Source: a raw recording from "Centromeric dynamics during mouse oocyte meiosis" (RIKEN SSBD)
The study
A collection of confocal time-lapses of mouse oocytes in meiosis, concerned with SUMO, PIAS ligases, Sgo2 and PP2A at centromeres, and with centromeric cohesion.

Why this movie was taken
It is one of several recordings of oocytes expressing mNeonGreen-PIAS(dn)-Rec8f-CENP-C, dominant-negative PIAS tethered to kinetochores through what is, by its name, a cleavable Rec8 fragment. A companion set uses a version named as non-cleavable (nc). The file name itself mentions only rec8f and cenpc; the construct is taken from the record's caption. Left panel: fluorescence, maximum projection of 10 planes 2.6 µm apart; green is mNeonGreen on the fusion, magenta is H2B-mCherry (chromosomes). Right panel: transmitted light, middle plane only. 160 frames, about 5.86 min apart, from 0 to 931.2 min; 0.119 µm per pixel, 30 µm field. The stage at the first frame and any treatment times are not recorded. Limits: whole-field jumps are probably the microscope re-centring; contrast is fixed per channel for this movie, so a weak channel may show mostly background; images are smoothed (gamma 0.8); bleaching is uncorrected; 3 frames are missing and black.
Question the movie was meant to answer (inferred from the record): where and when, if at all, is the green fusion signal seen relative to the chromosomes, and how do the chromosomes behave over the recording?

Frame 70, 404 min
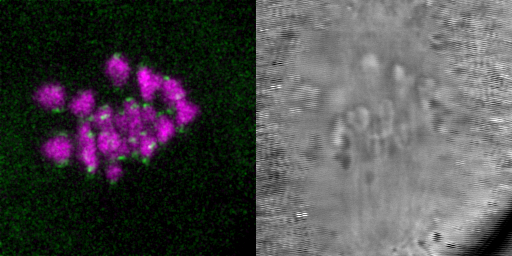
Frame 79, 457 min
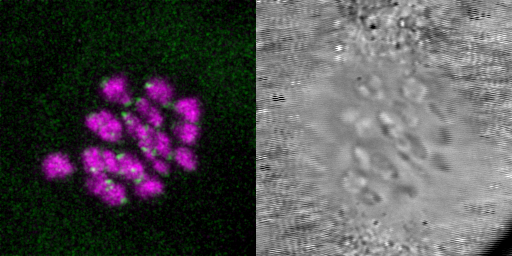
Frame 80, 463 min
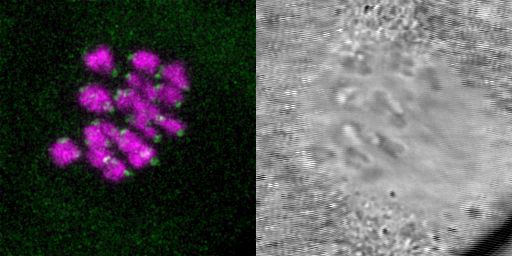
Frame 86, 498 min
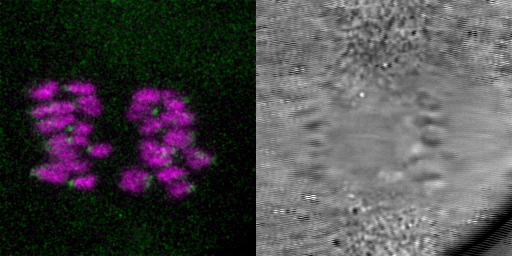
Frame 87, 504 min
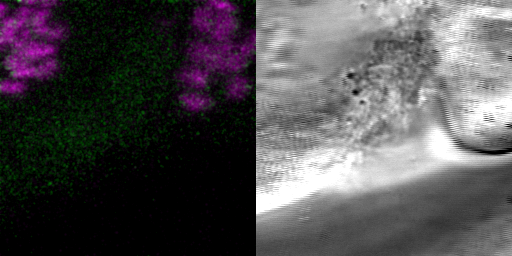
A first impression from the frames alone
The kinetochore-tethered fusion is lost abruptly at anaphase I while dyads apparently stay joined. Seen: mNeonGreen-PIAS(dn) foci are distinct on the plate (474 min; 492 min in the notes), few and weak one frame after homologues part (498 min), and barely visible at 504 min. About 19-20 bodies resolve later in meiosis II, so most sisters probably stay paired. Notes on companion movies: the non-cleavable version keeps its foci through anaphase I. Known: Sgo2-PP2A protects centromeric Rec8 at this stage. Inference: the Rec8 fragment at the CENP-C site is cut while cohesin nearby remains protected. Protection could be confined to the inner centromere, the fragment could lack the protected sites, or excess fusion could outrun the phosphatase.

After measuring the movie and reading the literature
Kinetochore-tethered cleavable tag dims at anaphase I, then partly returns
A green protein tied to kinetochores through a cleavable cohesin fragment dims as the first meiotic division starts, more than the chromosome marker does in this oocyte, but faint spots remain and brighten again within about half an hour, and only some sister movies show the same.

The decisive tests cannot be run on this dataset: there is no separase-inhibited movie and no z-stack. The one available test, the non-cleavable fusion, came out mixed.

When homologues part in meiosis I, separase cuts Rec8 on chromosome arms while shugoshin-PP2A spares pericentromeric Rec8 (established). This oocyte carries dominant-negative PIAS tied to CENP-C through a Rec8 fragment, cleavable by name. The first reader saw its foci vanish at anaphase I and argued that the fragment is cut while nearby cohesin is protected.

The drop exists. Focus brightness goes from 0.89 of plate at frame 85 to about 0.46 at frame 86 and 0.40 at frames 89-90. Part is optics: histone red falls to about 0.76, and at frame 87 the field has jumped and both sets are cut by its edge. By frames 89-90 red is back to 0.96 and green is not, so a specific fall of about half remains in this oocyte. It is not total loss. Spots stay visible and brighten to 0.78 by frames 96-97, before fading to a quarter in the next division. Crowding in compact telophase chromatin can explain the return; integrated green, which mixes in diffuse signal, shows no lasting loss.

Three to four frames after onset, green relative to red is below 0.5 in 3 of 4 cleavable oocytes, one of them cut by the field edge, and in 0 of 2 non-cleavable ones. Cleavable L25 does not show it. Non-cleavable L24 also dims at onset, and by five to seven frames overlaps the cleavable movies. I chose the window after seeing the data. The maximum projection of planes 2.6 µm apart could drop small foci while sparing bulky chromatin, so red does not exclude an optical cause.

What is seen is a brief, partial fall in focus brightness at anaphase I in these oocytes. What is untested is separase as the agent, and why a fragment beside the protected centromere would be cut. Cleavage remains the best explanation, about 65%, because the construct appears designed for it. That sisters stay joined rests on roughly 20 bodies counted by eye on a crowded plate.

The source is very probably Ding et al. 2018, known only through a citing paper; the files are named for its Figure 4A-C, so the loss is presumably shown there. The nearest paper I opened reports that core-centromere Rec8 is cut during meiosis I while pericentromeric Rec8 persists, the cut being delayed past telophase I by shugoshin. Only the timing would be new, and it is untested.

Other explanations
Optical dimming only (thinner or deeper chromosomes, foci between planes 2.6 µm apart, edge cropping): contributes in 6 of 6 movies, as red falls to about 0.64-0.82 around onset. It does not readily explain main and L52 at +4, where red is 0.96 and 0.91 and green 0.41 and 0.39; but small foci can be missed between planes more easily than bulky chromatin, so red is an imperfect control. As sole cause about 15%.
Oocyte-to-oocyte variation: four against two oocytes, L25 overlaps nc L24; about 10%.
Release of the CENP-C fusion at anaphase without cleavage: nc keeps foci, which argues against; about 7%.
Bleaching or dilution: fits the slow MI decline, not a step in 1-2 frames; about 3%.
Re-brightening: kinetochore overlap in compact telophase chromatin is sufficient, since nc movies rise too (L21 up to 1.77, L24 up to 1.13); reloading of fresh fusion is not excluded.
Why the fragment is cut while dyads stay joined (place, missing PP2A-responsive sites, excess fusion): not separated by these movies.

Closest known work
Nearest opened: PMC8629431 (passages). Endogenous Rec8 at the mouse centromere core is cut during meiosis I while pericentromeric Rec8 survives to MII. Same: Rec8 near CENP-C is cut while sisters stay joined. Differs: SGOL2 delays that cut until after telophase I, here the fall starts at anaphase onset; fixed super-resolution of real cohesin rather than a live tethered fragment. Left as new: at most the earlier timing of a tethered fragment, untested.
PMC12017502 (passages): H2B-tethered Scc1 and Rec8 separase sensors in live mouse oocytes lose eGFP from chromosomes on cleavage, with the same timing. Differs in a chromatin-wide tether.
PMC12436617 (passages): chromosome-tethered separase sensor; cites Ding 2018 for PIAS/SUMO in pericentromeric cohesin after anaphase I.
PMC9656630 (passages): review; Ser482 needed for cleavage of a Rec8 sensor.
PMC5612927 (opened, no sensor text found), PMC8013787 (passages, background on Sgol2-PP2A).

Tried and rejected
Integrated green over chromatin: diffuse green on compact chromatin raises it (about 47,000 in one set at frame 90, 95,000 at frame 96, against 83,000-114,000 for both sets on the plate, frames 80-85); taken at face value it shows no loss per set by frame 96. That goes against my reading, and I set it aside because it mixes foci with diffuse signal.
Top-20 score without floor subtraction: floor near 20-28 hides weak foci.
Fixed top 20 on single sets: biased against them, replaced by top 10 per set.
Cytoplasmic green as a sign of released fragment: varies 0.3-1.7 fold with stage jumps.
Frame 87 (504 min) as evidence of loss: displaced, edge-cut, dim in red too.
Searches for the source paper and for a kinetochore-tethered Rec8 sensor found neither in open text.
Not run: 3D photometry, separase inhibition (no data); two non-cleavable movies (L2, L12) could not be opened within the limit.

